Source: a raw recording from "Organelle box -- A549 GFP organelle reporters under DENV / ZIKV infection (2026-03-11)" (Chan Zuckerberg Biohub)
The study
Live A549 human lung adenocarcinoma cells, each well carrying one GFP-tagged organelle marker, were imaged in 3D every 6 h on a spinning-disk confocal in two uninfected wells, a Dengue-virus well and a Zika-virus well. The collection allows organelle markers to be compared across these conditions; the archive gives no virus dose.

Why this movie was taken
It is one of 17 uninfected control fields with this marker (wells A6 and B6), here from well A6. Left panel: GFP-tagged GOLGA2, a Golgi apparatus marker, as the archive's maximum projection, which may not span the cells' whole depth; it is reduced in size and shown with gamma 0.7 and fixed contrast, so the brightest parts can saturate. Right panel: label-free phase of the same field, one plane, reconstructed from brightfield. There are only 4 frames, at 0, 6, 12 and 18 h after the first; 0.353 µm per pixel. Cells can move, divide or detach unseen between frames. Bleaching, drift and focus are not corrected. No channel reports infection, and fields of one well may overlap and are not independent replicates.

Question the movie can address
Without virus, what do the GOLGA2 signal and the cells look like at each time point, and does anything differ between frames?

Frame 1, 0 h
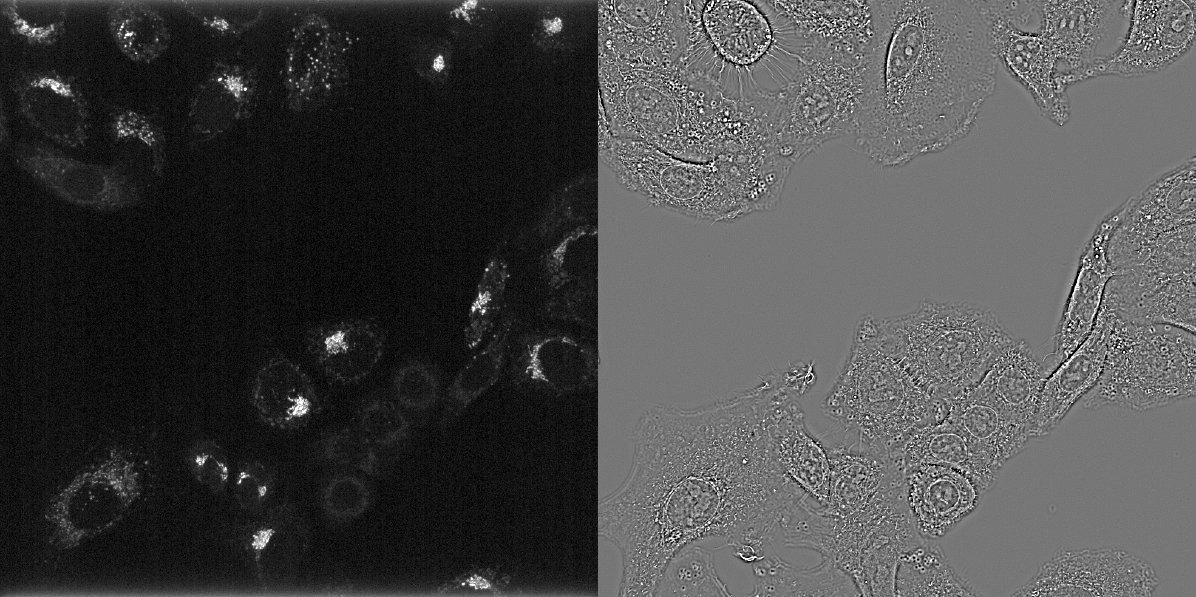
GOLGA2 (GM130) is a cis-Golgi matrix protein that helps tether incoming ER-derived vesicles and supports the linking of Golgi stacks into a ribbon. In interphase mammalian cells, dynein and microtubules usually gather that ribbon beside the nucleus, near the centrosome; at mitotic entry it is unlinked and fragmented, then rebuilt in each daughter. Flaviviruses replicate on ER membranes and their virions mature through the Golgi, so this uninfected well shows how much Golgi shape varies without virus.

The A549 cells are growing as subconfluent, spread islands with open substrate between them. Many hold GOLGA2 in a compact, convoluted cluster on one side of the nucleus, as expected of an intact ribbon. Others differ already: two large, flat cells carry scattered puncta around or across the nuclear region, although their nuclei look like interphase nuclei. Two small neighbours each have two separate Golgi patches beside the nucleus, possibly sisters still rebuilding after division. A rounded cell anchored by retraction fibres has GOLGA2 in puncta and clumps, so it is probably entering mitosis, though detachment is possible. Several cells in the central island show only a faint perinuclear ring, perhaps from low or mislocalised reporter, or because their Golgi lies outside the projected depth. Dispersed GOLGA2 alone therefore cannot indicate infection.

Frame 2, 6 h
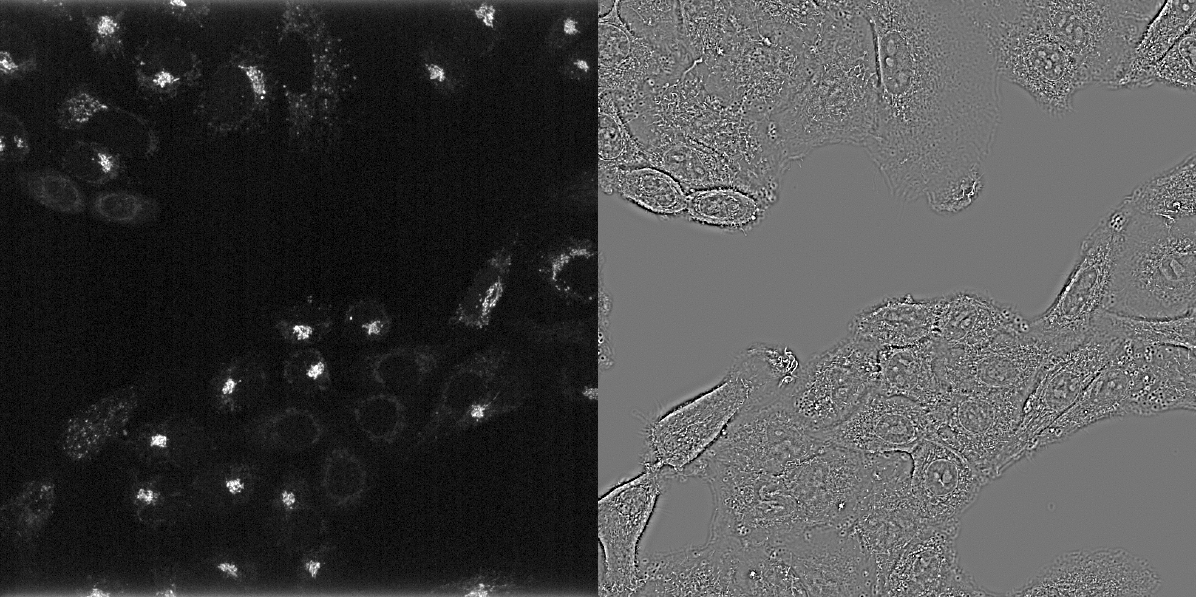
The uninfected culture is growing, and its Golgi ribbons are rebuilt or maintained as it does. Where two central cells held large GOLGA2 clusters, four smaller cells now each hold one compact cluster, so both probably divided, though six hours hides the mitoses. The neighbours with paired patches have given way to cells with single clusters, which fits ribbon reassembly if they are the same cells. The rounded cell is gone, and spread cells with compact Golgi occupy its area; division is likelier than loss, but unproven.

Other Golgi states persist. The large flat cell in the upper island still has scattered puncta and an interphase nucleus, so its dispersal is not simply brief mitotic fragmentation. Yet its Golgi elements have moved: few now lie over the nucleus, and most sit between it and the free lamella, away from the neighbouring cell. Two narrower cells with puncta lie near the site of the other flat cell, possibly its daughters. A faint-signal cell at the free margin of the upper island is replaced by two small, adjoining cells with equally faint perinuclear rings, probably sisters. This favours inherited low or mislocalised reporter over a Golgi missed by the projection.

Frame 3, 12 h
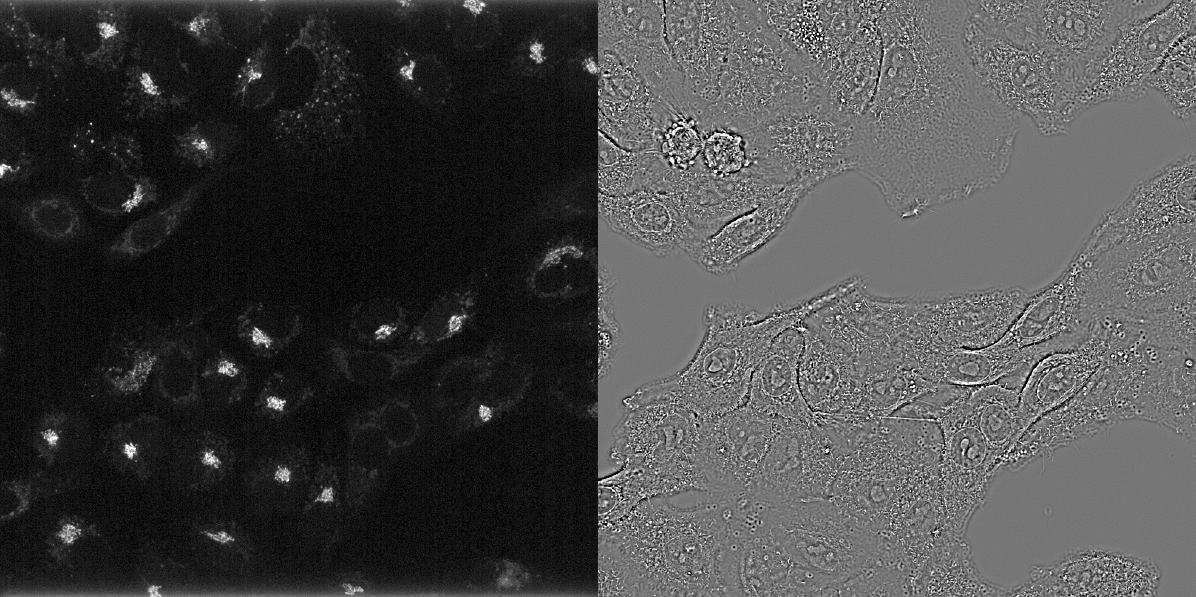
The uninfected cells keep spreading and moving while most hold one compact GOLGA2 cluster beside the nucleus, so ribbon organisation withstands this remodelling. The central island has all but closed the gap on its flank, where a narrow cell with scattered puncta stood at 6 h. A flatter cell near that site now has granular GOLGA2 gathered in a crescent on one side of its nucleus. If it is the same cell, its Golgi elements are probably being drawn inward along microtubules, so dispersal can be partly reversible. A large cell at the far flank points the same way: its granular, broken arc of 6 h is now one more continuous arc. The large flat cell in the upper island has widened its lamella but stays dispersed, its puncta now a broad field on the lamellar side of the nucleus.

Two adjoining rounded cells have appeared in that island, one with a few bright GOLGA2 puncta, the other with dimmer ones. They are probably sisters finishing division, each with a share of mitotic Golgi fragments, although their rough surfaces leave apoptosis possible. The faint presumed sisters nearby have spread and begun to diverge, still without a bright cluster, further supporting inherited low or mislocalised reporter.

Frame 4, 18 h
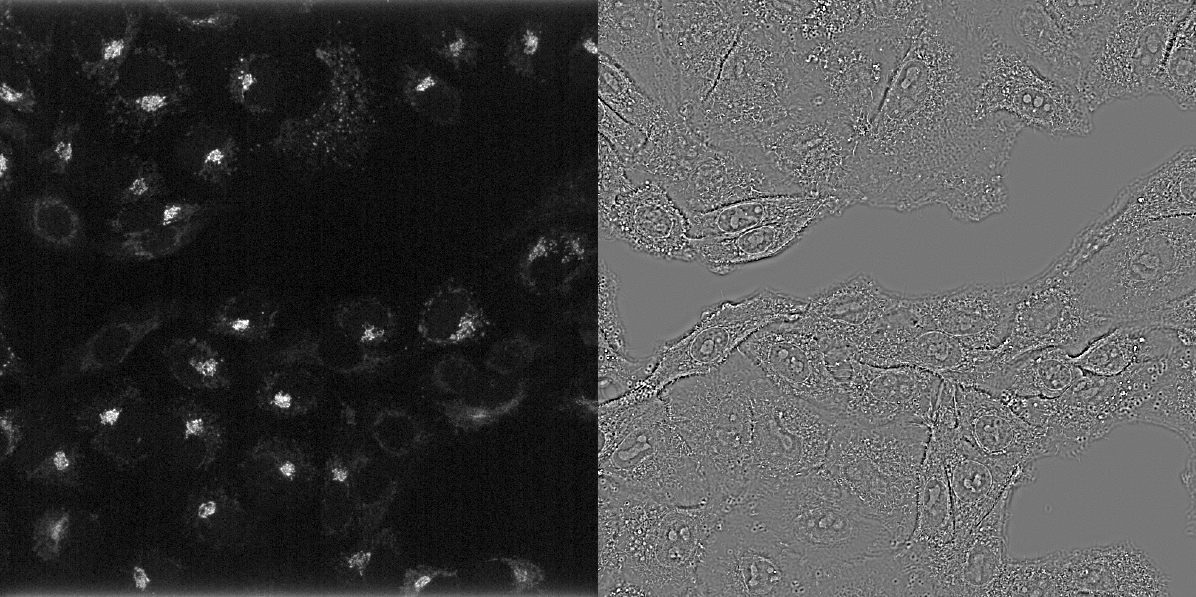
The uninfected culture ends with most cells still holding one compact GOLGA2 cluster, while a few remodel theirs. The two rounded cells of the upper island are gone, and spread cells with small, modest clusters occupy their area. That fits sisters respreading and regathering their Golgi, making apoptosis less likely. In the central island, an apparently faint elongated cell has given way to two small adjoining faint cells, probably another low-reporter division.

Compact Golgi can also loosen without virus. The clearest case lies beside that faint pair: a flat, vesicle-rich cell has lost the very bright, dense cluster it held at 12 h and now shows only a short streak within a diffuse, fibrous arc. Clusters elsewhere stay sharp, so the whole field has not lost focus, but this Golgi may have moved partly out of the projected depth. A large cell at the far flank, with a continuous arc at 12 h, now has separate clumps over an interphase-looking nucleus; its arc was already broken at 6 h, so it may simply fluctuate. A neighbouring cell has broadened, and its cluster now extends into granules around the nucleus. The large flat cell remains dispersed, its puncta still on the lamellar side. A faint elongated cell now occupies the crescent cell's site, so the inward gathering I proposed at 12 h cannot be confirmed.

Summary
GOLGA2 (GM130) helps tether ER-derived vesicles at the cis-Golgi and supports ribbon linking. In other work, dynein and microtubules gather the ribbon beside the nucleus; it is unlinked in G2, disassembled in mitosis, then rebuilt (PMC9263219). At 0 h, most bright A549 cells held a compact juxtanuclear cluster, but two large flat cells had scattered puncta, several central cells showed only faint perinuclear rings, and a rounded cell held puncta and clumps. By 6 h, four smaller cells with single clusters stood where two had been, and two adjoining faint cells had replaced one, both probably divisions. By 12 h, the islands had spread, and two rounded, probably post-mitotic cells with GOLGA2 puncta had appeared in the upper island. By 18 h, spread cells with modest clusters occupied their area, while three cells of the central island had looser Golgi. Open substrate fell from roughly 38% to 15% of the field as most cells kept or rebuilt compact ribbons. One flat cell stayed dispersed throughout, its puncta shifting to the lamellar side of the nucleus. No mitosis or ribbon assembly was seen directly.

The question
This movie answers partly. In all four frames, the commonest bright GOLGA2 pattern is one compact cluster beside the nucleus, in spread, attached cells. Scattered puncta, arcs and faint rings are a minority at every time. Between frames, cell crowding and the shape of individual Golgi change: paired patches at 0 h give way to single clusters at 6 h, rounded cells appear at 12 h and are gone at 18 h, a broken arc at 6 h is continuous at 12 h and in clumps at 18 h, and one dense cluster becomes a diffuse arc by 18 h. I see no culture-wide shift toward dispersal: bright Golgi become more numerous (about 21 to 28), with little change in typical size. Six-hour gaps make cell identities uncertain, the projection may miss some Golgi, and one field cannot give rates for the well or a comparison with infection.

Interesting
First, faint-signal cells lie in groups and seem to produce faint daughters (0 to 6 h, and 12 to 18 h). Similar groups appear in two other uninfected fields, one in each well. They could be lineages with silenced or absent tag, leaving mostly background. I am moderately confident. Antibody staining for GOLGA2 and GFP, with lineage tracking, would separate lost tag from altered Golgi.

Second, the large flat cell kept dispersed puncta for 18 h without apparent division, while they moved from over and around the nucleus to its lamellar side. Senescence, polyploidy, or loss of microtubule-based gathering could explain the dispersal; GM130 is dispersed in senescent human fibroblasts (PMC4661525). The persistence is clear, but the cause is a guess. DNA content, senescence-associated β-galactosidase, and tubulin and centrosome staining would test these.

Third, two Golgi loosened in cells with interphase-looking nuclei by 18 h: the flank cell's arc became clumps, and a dense cluster became a diffuse arc. This could be ribbon unlinking in G2, before mitosis, or a change in spreading or projected depth. The flank arc was also broken at 6 h and continuous at 12 h, so ordinary fluctuation is as likely there. Confidence is low. Full-depth imaging every few minutes with a cell-cycle reporter would decide, and photobleaching could test ribbon continuity.

